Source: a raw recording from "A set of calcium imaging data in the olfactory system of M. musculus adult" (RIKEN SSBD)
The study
In vivo two-photon GCaMP imaging of the adult mouse olfactory system, from sensory neurons to mitral/tufted cells, comparing activity during nasal airflow and during odors at several dilutions.

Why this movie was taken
It is one trial of a concentration series with acetophenone or guaiacol mixtures and a blank. A tracheotomized living mouse received artificial sniffing (one cycle per 0.6 s, inferred). GCaMP3 reports calcium in olfactory bulb mitral/tufted cells (dendrites in glomeruli, inferred). Odor: mixture containing acetophenone, 1:8100 (inferred from the file label; proportions unknown). Stimulus times are not recorded; onset near 55 s is inferred from sampled trials of the series; the end is unknown. Both panels show the same 509 x 24 µm strip, 0.66 µm per pixel. Top: fluorescence, gray, lightly smoothed. Bottom: dF/F against the mean of 48-53 s, blurred by 4 µm: black no change, red +30%, yellow +80%, white +150% or more, blue -25%, cyan -50%. 207 frames, 0.106 s apart, each the mean of 3 scans, cover 48.0-69.8 s of a 73 s recording. No motion or bleaching correction; detector offset not subtracted.

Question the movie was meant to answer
Does the calcium signal along the strip change during the trial and, if so, where, when and in which direction?

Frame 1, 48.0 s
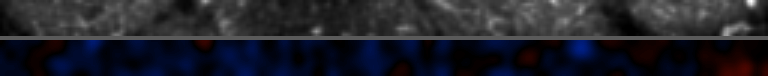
Mitral and tufted cells, the output neurons of the olfactory bulb, are resting here under rhythmic artificial airflow, before the odor is expected. The strip probably crosses several glomeruli, where their apical dendrites branch into tufts: GCaMP3 fills a fine, mottled neuropil, interrupted by darker gaps that could be periglomerular borders or blood vessels. In the mouse bulb, each glomerulus gathers axons from sensory neurons expressing one odorant receptor. Their glutamate depolarizes the tufts, and calcium enters through voltage-gated channels and NMDA receptors, while periglomerular and granule interneurons inhibit the output cells. Sensory neurons also respond to the pressure of airflow, so even clean air can pace mitral/tufted activity.

The trial asks whether a very dilute mixture containing acetophenone raises or lowers calcium above this airflow-driven background, and in which glomeruli.

At this moment calcium sits close to its pre-odor mean. Most of the strip lies slightly below it, and one patch beside the brightest processes, near one end, lies modestly above. This could be one phase of the 0.6 s airflow cycle, ongoing local activity, or photon noise and slight tissue movement; one frame cannot separate them. No glomerulus-sized response stands out.

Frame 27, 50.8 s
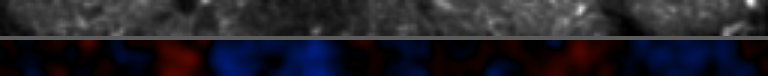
Mitral and tufted cells across the strip are already paced by the 0.6 s airflow cycle before the expected odor. In one stretch about 80 µm wide, roughly the size of a glomerulus, calcium crests near 48.2, 48.7, 49.4, 50.0 and 50.5 s, reaching 3-12% above its mean and dropping 5-10% below it in between. The near-end, middle and far neuropil swing at the same period by roughly 3-5%, and the near-end region crests about 0.07 s after the 80 µm stretch, so the regions do not rise quite in step.

This pacing fits sensory neurons that also sense the pressure of airflow (PMC8007577): each inhalation probably brings a small pulse of glutamate, and tufts in one glomerulus, sharing that input, rise together. GCaMP3 signals halve in about 0.2 s in cortical neurons (PMC3465963), fast enough to follow the cycle, though blunted. A brightness change of the whole strip would not give region-specific lags, and the neuropil hardly shifts sideways, but small axial movement could add to the swing. The weak rise beside a dark gap at 50.7 s is especially ambiguous.

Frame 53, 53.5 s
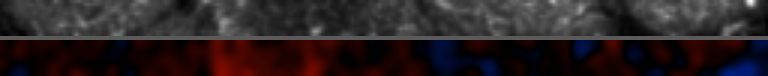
Mitral and tufted cells keep following the airflow cycle around their resting calcium level, and the odor is not expected yet. The 80 µm stretch crests at 51.1, 51.8, 52.3, 52.9 and 53.5 s, each time only about 1-8% above its mean, with dips to 6-7% below. The rise at 53.5 s is one of the larger ones, reaching about 15% beside the brighter processes, and its fairly sharp edge there supports one glomerulus whose tufts are driven together.

The modest rise of nearly the whole strip at 51.2 s and its lowering at 52.1 s are a crest and a trough of the same rhythm, as expected if airflow drives sensory input to several probable glomeruli at once. External tufted cells, which burst spontaneously in slices, could help each glomerulus amplify the pulse, but spontaneous bursts alone would not keep neighboring glomeruli on one clock. Crest heights vary from cycle to cycle, so noise or slight axial movement may contribute. The rise beside the dark gap is not sustained after 50.8 s. No lasting change has begun.

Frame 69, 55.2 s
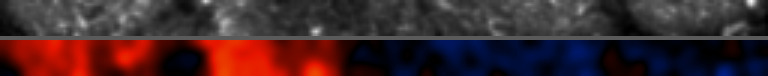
Mitral and tufted cells now raise their calcium strongly in two neighboring regions, but probably for different reasons. The 80 µm stretch is in a trough about 10% below its mean at 55.0-55.1 s, and by 55.2 s it is roughly 35-40% above it beside the brighter processes and about 20% farther along. The near-end neuropil rises with it to about 20%, while the dark gap between them stays near baseline.

The fine processes brighten in place and the gap does not, which argues against movement. The 80 µm stretch shows no such jump in the matched blank trial, so receptors feeding this probable glomerulus likely bind a mixture component, and sensory axon glutamate depolarizes the tufts. The near-end region does jump at the same moment in the blank, so its rise is not evidence of odor; a change in flow or pressure when the stimulus line switches could drive it through mechanically sensitive sensory neurons.

Beyond a sharp border, the other neuropil lies slightly below baseline, no lower than its usual airflow troughs, so lateral inhibition is not shown.

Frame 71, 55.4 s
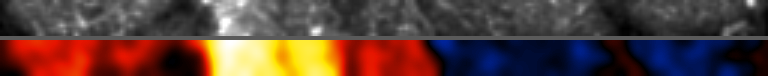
Mitral and tufted cells in the main responding stretch drive their calcium steeply upward: from about 35-40% above baseline beside the brighter processes at 55.2 s to about 100-110% at 55.3 s, nearing 140% there by 55.4 s. This far exceeds the earlier airflow swings of about 10%, and nothing like it occurs in the blank, so odor-driven input is the likely cause. A dimmer band divides the stretch, so it may hold two glomeruli or unevenly driven tufts.

The adjoining neuropil, about 55-65 µm wide, now joins: near baseline at 55.2 s, it rises to about 25% by 55.4 s. Its far border stays fixed while its interior brightens, which fits a separate glomerulus better than a spreading wave or scattered light. The matching region in the blank trial also rises by about 25% at this moment, so this first step could be airflow or switching drive rather than odor.

The near-end region peaks near 27% and has begun to fall, like the brief burst in the blank. The remaining neuropil stays slightly below baseline without clearly deepening, so active suppression is still unproven.

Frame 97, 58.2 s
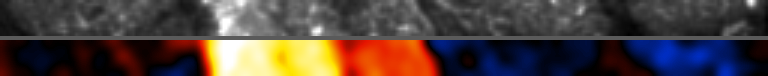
Mitral and tufted cells in the main stretch hold calcium high while still following every airflow cycle. Averaged over the stretch, it crests at about 115-125% near 55.8, 56.4, 57.0, 57.7 and 58.2 s and dips to 85-95% between, passing 150% beside the brighter processes. Sustained for 3 s, this points to odor-driven glutamate arriving with each inhalation. The crests come about 0.07 s earlier in the cycle than before the odor, a shift the blank lacks; faster odor-driven recruitment could cause it, though indicator saturation may distort timing.

The adjoining probable glomerulus reaches 50% by 55.9 s and swings between about 30 and 60%, cresting roughly 0.1 s after its neighbor. Its separate timing argues against scattered light, and its level exceeds the roughly 10-25% seen in the blank.

The near-end region falls to baseline by 55.8 s, dips below it, then pulses up to 10-17%. In the blank it stays below baseline here, so a weak odor drive may follow the switching burst.

Neuropil beyond the far dark gap sinks to about 10-13% below baseline and nearly loses its airflow swing, while the middle region keeps both level and swing. The blank shows no such loss. Local inhibition, or odor suppression of the sensory neurons themselves, is now more plausible than a focus shift.

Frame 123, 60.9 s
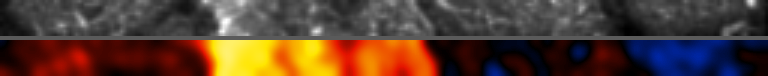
Mitral and tufted cells in the main stretch stay strongly activated about 5.5 s after the response began, still one pulse per airflow cycle. Calcium crests at 58.8, 59.4, 60.0 and 60.7 s and dips in between; the crests slip from about 115% to 105% and the troughs from about 80% to 70%, so adaptation is only mild. The adjoining probable glomerulus crests at about 60% and dips to 30-35% every cycle without declining, so its drive is not fading with its neighbor's.

The near-end region pulses weakly, to about 10-17%, and crests roughly 0.2 s after the main stretch, so it is often high while the main stretch is low. Such lags fit glomeruli being driven at different phases of one inhalation; inhalation-linked output timing also varies widely elsewhere (PMC6597857).

Neuropil beyond the far gap stays 10-13% below baseline with almost no airflow swing, while the middle region keeps returning toward zero each cycle. A uniform brightness change cannot explain this, and the far tufts keep their pattern, so reduced sensory drive or local inhibition, probably through periglomerular or short-axon cells, is likelier; in other mouse glomeruli such suppression grows with excitation nearby (PMC11908152). A small local focus shift is not fully excluded.

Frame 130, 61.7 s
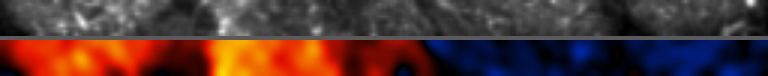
Mitral and tufted cells in the near-end region fire an abrupt, shared burst while the main response weakens. The burst lifts calcium from about 10% above baseline at 61.1 s to nearly 50% at 61.3 s and 53% at 61.4 s, with some processes above 60%, then it eases. Processes across a stretch about 100 µm wide brighten in place almost together while the dark gap beside them barely changes, which fits one glomerulus with shared input and electrical coupling. The blank trial shows the same burst at 61.3 s, pairing with the one at 55.3 s, so odor is not its cause; a flow or pressure change when the stimulus line switches back is the likeliest trigger.

The main stretch crests near 140% beside the brighter processes at 61.2 s, then falls to about 70% there by 61.7 s, already below its previous troughs. The adjoining probable glomerulus drops from about 40% to 12%. If the burst marks the switch, odor delivery is probably ending now, roughly 6 s after it began; a deep airflow trough alone explains this less well.

The middle neuropil dips slightly below baseline and the far region stays low, still compatible with inhibition.

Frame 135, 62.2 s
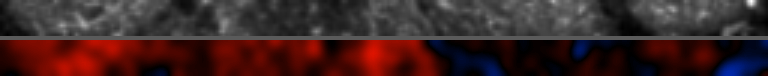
Mitral and tufted cells in the main stretch lose most of their odor-evoked calcium in half a second: beside the brighter processes it falls steadily from about 70% above baseline at 61.7 s to 35% at 62.0 s and 15% by 62.2 s, skipping the airflow crest due near 61.8 s. The signal halves in roughly 0.2-0.3 s, close to the 0.2 s reported for GCaMP3 in cortical neurons (PMC3465963), so firing has probably almost stopped. Following the near-end switching burst, this favors the end of odor delivery, though strong inhibition is still possible until we see whether calcium recovers.

The adjoining probable glomerulus instead climbs back from 12% to just over 20%, so its output cells are not simply following their neighbor. The near-end burst decays to about 15%.

Beyond the far gap, neuropil leaves its long depression within 0.2 s, reaches about 17% above baseline at 61.9-62.0 s and subsides to 5%. The blank shows no such rise, while the stronger acetophenone-mixture trials do, so it probably depends on odor: release from suppression with a brief rebound. Mouse bulb output neurons recorded elsewhere also include a group that fires after odor ends (PMC13066794). The middle region rises only weakly, so a uniform brightness change is unlikely.

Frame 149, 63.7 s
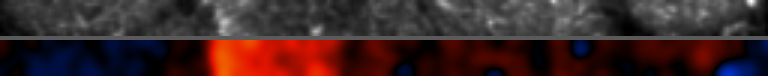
Mitral and tufted cells in the main stretch have lost their sustained odor response but not their airflow rhythm: pulses return from a low floor and begin to grow. Calcium crests at about 22% above baseline at 62.5 s, 18% at 63.1 s and 30% at 63.7 s, the last near 45% beside the brighter processes, and nearly empties between them, to 2% at 63.5 s. The crests are 0.6 s apart and, unlike those during the plateau, no longer early in the cycle. The floor's collapse favors odor removal. Yet these pulses exceed the pre-odor swings, and the same stretch lies at or below baseline in the blank, so residual odor in the nose or raised excitability after the odor probably strengthens each one.

The adjoining probable glomerulus crests near 24% at 62.6 s, then decays to 3-5% and barely joins the last pulse, again showing separate drive. The near-end region settles about 3% below baseline, too little to argue for inhibition.

Beyond the far gap, neuropil pulses with airflow again, cresting at about 15%, 10% and 6%, so both its level and its rhythm have returned, consistent with released suppression.

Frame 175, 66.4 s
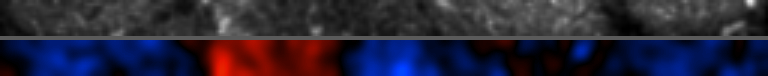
Mitral and tufted cells in the main stretch strengthen their airflow-locked pulses instead of settling. Calcium crests at 64.3, 64.9, 65.5 and 66.1 s, one crest per 0.6 s cycle, reaching about 33, 39, 44 and 42% on average and about 70-75% beside the brighter processes in the last two. Each time it drains to only 11-16% before the next pulse. Growth over several cycles, seconds after the plateau collapsed, could come from residual odor as strong inhibition or receptor adaptation lifts, or from lasting excitability of the output cells that magnifies each inhalation. In the sampled trials of the series this late activity is larger at the stronger acetophenone mixtures and absent in the blank, so it probably depends on the odor that came before.

The adjoining probable glomerulus loses its remaining elevation, turns negative at about 64.6 s and reaches 7-15% below baseline, with a weak airflow swing. The blank drifts about 5% low over the same period, so only part of this needs inhibition, perhaps from periglomerular cells. The near-end region sinks 4-9%, no more than in the blank, while the middle swings around zero.

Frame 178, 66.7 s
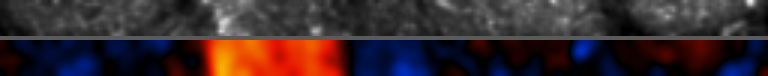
Mitral and tufted cells in the main stretch fire the next synchronized pulse of the airflow rhythm. Calcium climbs from about 30% above baseline beside the brighter processes at 66.4 s to about 63% by 66.6 s, and in the interior from about 13% to 36%, then levels off at 66.7 s. All 80 µm rise within about 0.2 s between unchanged borders, as expected if tufts of one glomerulus share sensory input and electrical coupling; this weakens the earlier idea that the stretch holds two glomeruli. The crest comes 0.6 s after the one at 66.1 s and is as high, so the drive has stopped growing but is not yet fading. Residual odor or raised excitability could make each inhalation more effective.

The adjoining probable glomerulus edges from 15% to 8% below baseline, so its output cells take little part and may still be inhibited. The near-end depression eases from 9% to 4%, and the middle and far neuropil edge up to or just above baseline; these small rises match the shared airflow swing seen since before the odor.

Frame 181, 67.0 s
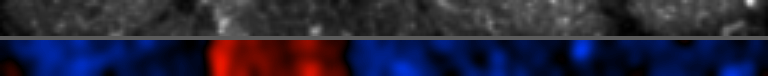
Mitral and tufted cells in the main stretch stop firing after their burst, or nearly so, and calcium drains from the tufts. It falls from about 40-60% above baseline at 66.7 s to roughly 25-30% beside the brighter processes and 10-15% in the interior by 67.0 s. That is about as fast as GCaMP3 clears, so little new calcium is probably entering. A crest followed by a fall lasting about 0.3 s, half an airflow cycle, fits drive that weakens between inhalations, perhaps sharpened by periglomerular inhibition.

The interior empties lower than both edges, so the dimmer band returns; this partly restores the possibility of two glomeruli or unevenly driven tufts.

The adjoining probable glomerulus stays 10-20% below baseline. The near-end region sinks again, and the weak middle and far rises fade to slightly below baseline. A shared airflow trough could explain this strip-wide dip, but so could a small focus or brightness change; neither readily explains the much larger fall confined to the main stretch.

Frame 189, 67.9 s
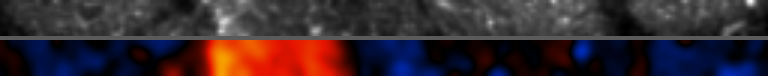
Mitral and tufted cells in the main stretch continue to fire once per 0.6 s airflow cycle. Calcium rises from about 30% above baseline beside the brighter processes at 67.0 s to about 60% at 67.3-67.4 s, drains again by 67.6-67.7 s, then climbs back to about 60% by 67.9 s. Troughs and crests are both 0.6 s apart and fall where the pre-odor rhythm would place them, so one airflow clock has paced this stretch from rest, through the odor plateau, to these pulses. Each inhalation probably delivers a pulse of sensory glutamate, and GCaMP3 clears only partly before the next. Because the crests are several times the pre-odor swings, residual odor or raised excitability probably strengthens each pulse; they are slightly lower than those near 66 s, so that boost may be starting to wane.

The interior dims most at both troughs, so the tufts are driven together but unevenly.

The adjoining probable glomerulus stays 7-13% below baseline, following the rhythm only weakly. Weak rises in the middle neuropil at 67.4 and 67.9 s share the timing and probably reflect the same airflow drive, though slight tissue movement could produce them.

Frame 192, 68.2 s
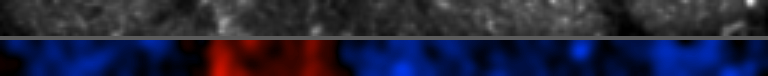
Mitral and tufted cells in the main stretch fall nearly silent again, and their tufts clear the last pulse of calcium. From about 60% above baseline beside the brighter processes at 67.9 s, calcium slips only slightly by 68.0 s, then drops to roughly 20-25% there and 5-7% in the interior by 68.2 s. This low comes 0.5-0.6 s after the last trough, as the airflow cycle predicts. It is a little deeper than before, so calcium is not building up from pulse to pulse.

The interior again empties more than the edges, supporting unevenly driven tufts or two glomeruli.

The weak middle rise fades by 68.1-68.2 s, and neuropil outside the main stretch sinks to about 7-13% below baseline. A shared airflow trough fits, since these regions have swung with the cycle from the start, on top of a slow decline of about 5% that the blank trial shows too. Slight focus movement could contribute, but because the tracheotomy separates breathing from nasal airflow, breathing movement need not follow the 0.6 s rhythm.

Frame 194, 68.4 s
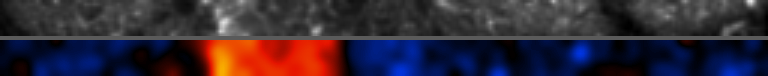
Mitral and tufted cells in the main stretch fire the next burst on schedule, the eleventh crest in an unbroken 0.6 s series since calcium collapsed at 62.2 s. Calcium beside the brighter processes climbs from about 25% above baseline at 68.2 s to 60-65% at 68.4-68.5 s, while the interior rises from 5-7% to about 30%. The upstroke begins from the expected trough and reaches the previous crest's height, as if each inhalation brings a similar pulse of sensory glutamate with little adaptation from one pulse to the next.

Edge and interior gain calcium together, which fits tufts of one glomerulus sharing input. The edge's larger percentage is not safe evidence of stronger drive, because the unsubtracted detector offset dilutes the signal most where resting fluorescence is dim.

The adjoining probable glomerulus stays about 12-13% below baseline right up to the border, still not recruited. Elsewhere the neuropil drifts slightly back toward baseline, which could be weak shared airflow drive or a small focus change.

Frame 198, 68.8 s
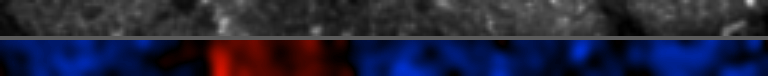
Mitral and tufted cells in the main stretch complete another pulse and fall nearly silent again. Calcium holds at about 60-65% above baseline beside the brighter processes until 68.5 s, then drains to roughly 25% by 68.8 s, and in the interior from about 30% to 5-10%. This trough falls 0.6 s after the last, like every trough since the odor response collapsed, which makes chance bursting an unlikely explanation and fits sensory glutamate arriving with each airflow cycle. The fall is gradual, as expected if firing stops and GCaMP3 unbinds calcium. The center dims slightly more than the far flank, again suggesting unevenly driven tufts.

The adjoining probable glomerulus edges back to 5% below baseline at 68.5-68.6 s, then sinks to about 10%. The middle and near-end regions follow a similar weak swing, and the far region ends about 11% down. Weak shared airflow drive on top of lingering inhibition and a slow signal decline could produce this, but so could rhythmic focus movement; the far larger swing confined to the main stretch is hard to explain by movement alone.

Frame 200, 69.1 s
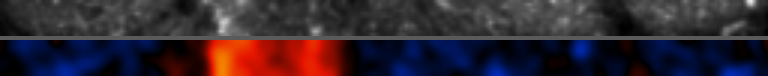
Mitral and tufted cells in the main stretch fire another airflow-timed burst, so pulses are still arriving about 14 s after the response began, but they are getting smaller. Beside the brighter processes, calcium climbs from about 25% above baseline at 68.8 s to 55% at 69.1 s, and the interior rises from about 7% to 23%. Averaged over the stretch the crest is 30%, against 36% one cycle earlier and 44% at the 65.5 s maximum. A fresh pulse of sensory glutamate still arrives with each airflow cycle, but whatever boosts it, residual odor or lasting excitability, appears to be fading.

Both flanks gain somewhat more than the center, as if the tufts share timing but differ in drive or dendrite density.

The adjoining probable glomerulus and other neuropil drift from about 10% below baseline to 4-6% below, without a burst. Weak shared airflow drive could lift them, but the dark gaps also brighten faintly, so slight focus movement or out-of-focus light may contribute.

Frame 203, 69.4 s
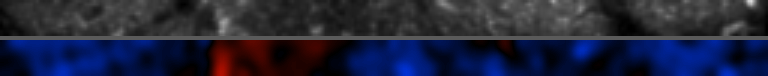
Mitral and tufted cells in the main stretch end another burst, and calcium drains from their tufts on the same rhythm. Beside the brighter processes, it eases from about 55% above baseline at 69.1 s to about 20% by 69.4 s. The interior drops from about 23% to 4%, its center almost to baseline. This trough, again 0.5-0.6 s after the last, is what a pause in sensory glutamate between inhalations would produce.

The trough is slightly deeper than before, in step with the shrinking crests, but neuropil on both sides also sinks to about 6-11% below baseline, including the adjoining probable glomerulus, so a falling baseline contributes as well. A shared airflow trough or slight focus change could lower the whole strip. Measured against that surrounding level, the main signal halves in about 0.2 s, close to the GCaMP3 decay reported in cortical neurons (PMC3465963), so little new calcium is probably entering.

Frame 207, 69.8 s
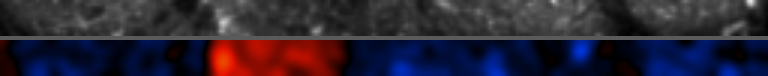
Mitral and tufted cells in the main stretch fire one more burst in the airflow rhythm, the weakest since about 63.1 s. Beside the brighter processes, calcium stays near 20% above baseline until 69.5 s, rises sharply by 69.6 s, crests near 45% at 69.7 s and begins to ease; the stretch as a whole reaches about 25%. Surrounding neuropil rises only a few percent during the jump, so this upstroke is hard to blame on focus change; synchronous sensory glutamate fits better. Crests have fallen cycle by cycle from 44% at 65.5 s, as expected if residual odor or raised excitability is fading.

The adjoining probable glomerulus stays about 6-13% below baseline, still not recruited.

Over the trial, airflow paces the strip throughout. One probable glomerulus adds a strong odor response from 55.2 to about 61.3 s and then enlarged airflow pulses; its neighbor responds more weakly and sinks slightly below baseline; the far region is suppressed and then released. The near-end region fires at 55.3 and 61.4 s much as it does in the blank trial, which probably marks stimulus switching. Residual odor and heightened airflow sensitivity still cannot be separated.

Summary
Mitral and tufted cells gather sensory glutamate in glomeruli, where each tuft's calcium reflects receptor input, airflow timing and local inhibition. From 48 to 55.1 s the whole strip followed the 0.6 s airflow cycle, with swings of roughly 5-10%. At 55.2 s one 80 µm stretch, probably a glomerulus, began a steep rise, nearing 140% beside its brighter processes at 55.4 s and passing 150% by 55.8 s. It stayed high until about 61.3 s, still pulsing every cycle and declining slightly, then fell to 10-15% by 62.2 s. The adjoining probable glomerulus pulsed between about 30 and 60% from 55.9 s, faded after 62.7 s and lay about 10% below baseline by 66 s. The near-end region burst at 55.3 and 61.4 s. Neuropil beyond the far gap sank 10-13% and nearly lost its airflow swing until 61.7 s, then rose to 17% at 61.9-62.0 s. The main stretch kept pulsing every 0.6 s: crests grew to about 44% at 65.5 s and shrank to 25% by 69.7 s.

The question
Yes, calcium changes. The main stretch rises from 55.2 s, holds high to 61.3 s and then pulses with airflow (58.2 s plateau, 68.2 and 69.8 s a late trough and burst). Its neighbor rises more weakly, beyond a modest rise of its own in the blank. The far region falls, then rebounds. The blank trial shows neither the main rise nor the far suppression and rebound, so odor is the probable cause, although one trial of each was compared. The blank does show both near-end bursts, so those are not odor responses; they probably mark stimulus switching near 55.2 and 61.2 s. Late dips of about 5% in the neighboring regions also occur in the blank and may be bleaching or drift. Unsubtracted detector offset makes the percentages underestimates.

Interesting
1. One airflow clock paces the main stretch before, during and after the odor, but crests come about 0.07 s earlier in the cycle during it and return afterwards. The blank shows no advance. Odor may recruit the glomerulus earlier in each inhalation. I am confident of the rhythm, less of the shift's cause, because indicator saturation could distort it. Test: log airflow and image glutamate with iGluSnFR.

2. The far region loses its airflow swing, from about 5% to 1%, while its level drops, and both recover within a second of the main collapse. Suppressed sensory input or local inhibition fits better than focus change, and suppression growing with excitation elsewhere is known in the bulb (PMC11908152). Confidence is moderate. Test: image sensory axons, and block GABA receptors locally.

3. Enlarged airflow pulses outlast the probable odor for at least 8 s. They are larger after stronger acetophenone mixtures and absent in the blank. Residual odor and lasting excitability both fit; confidence in either is low. Test: measure odor in the nose with a photoionization detector and flush it with clean air.

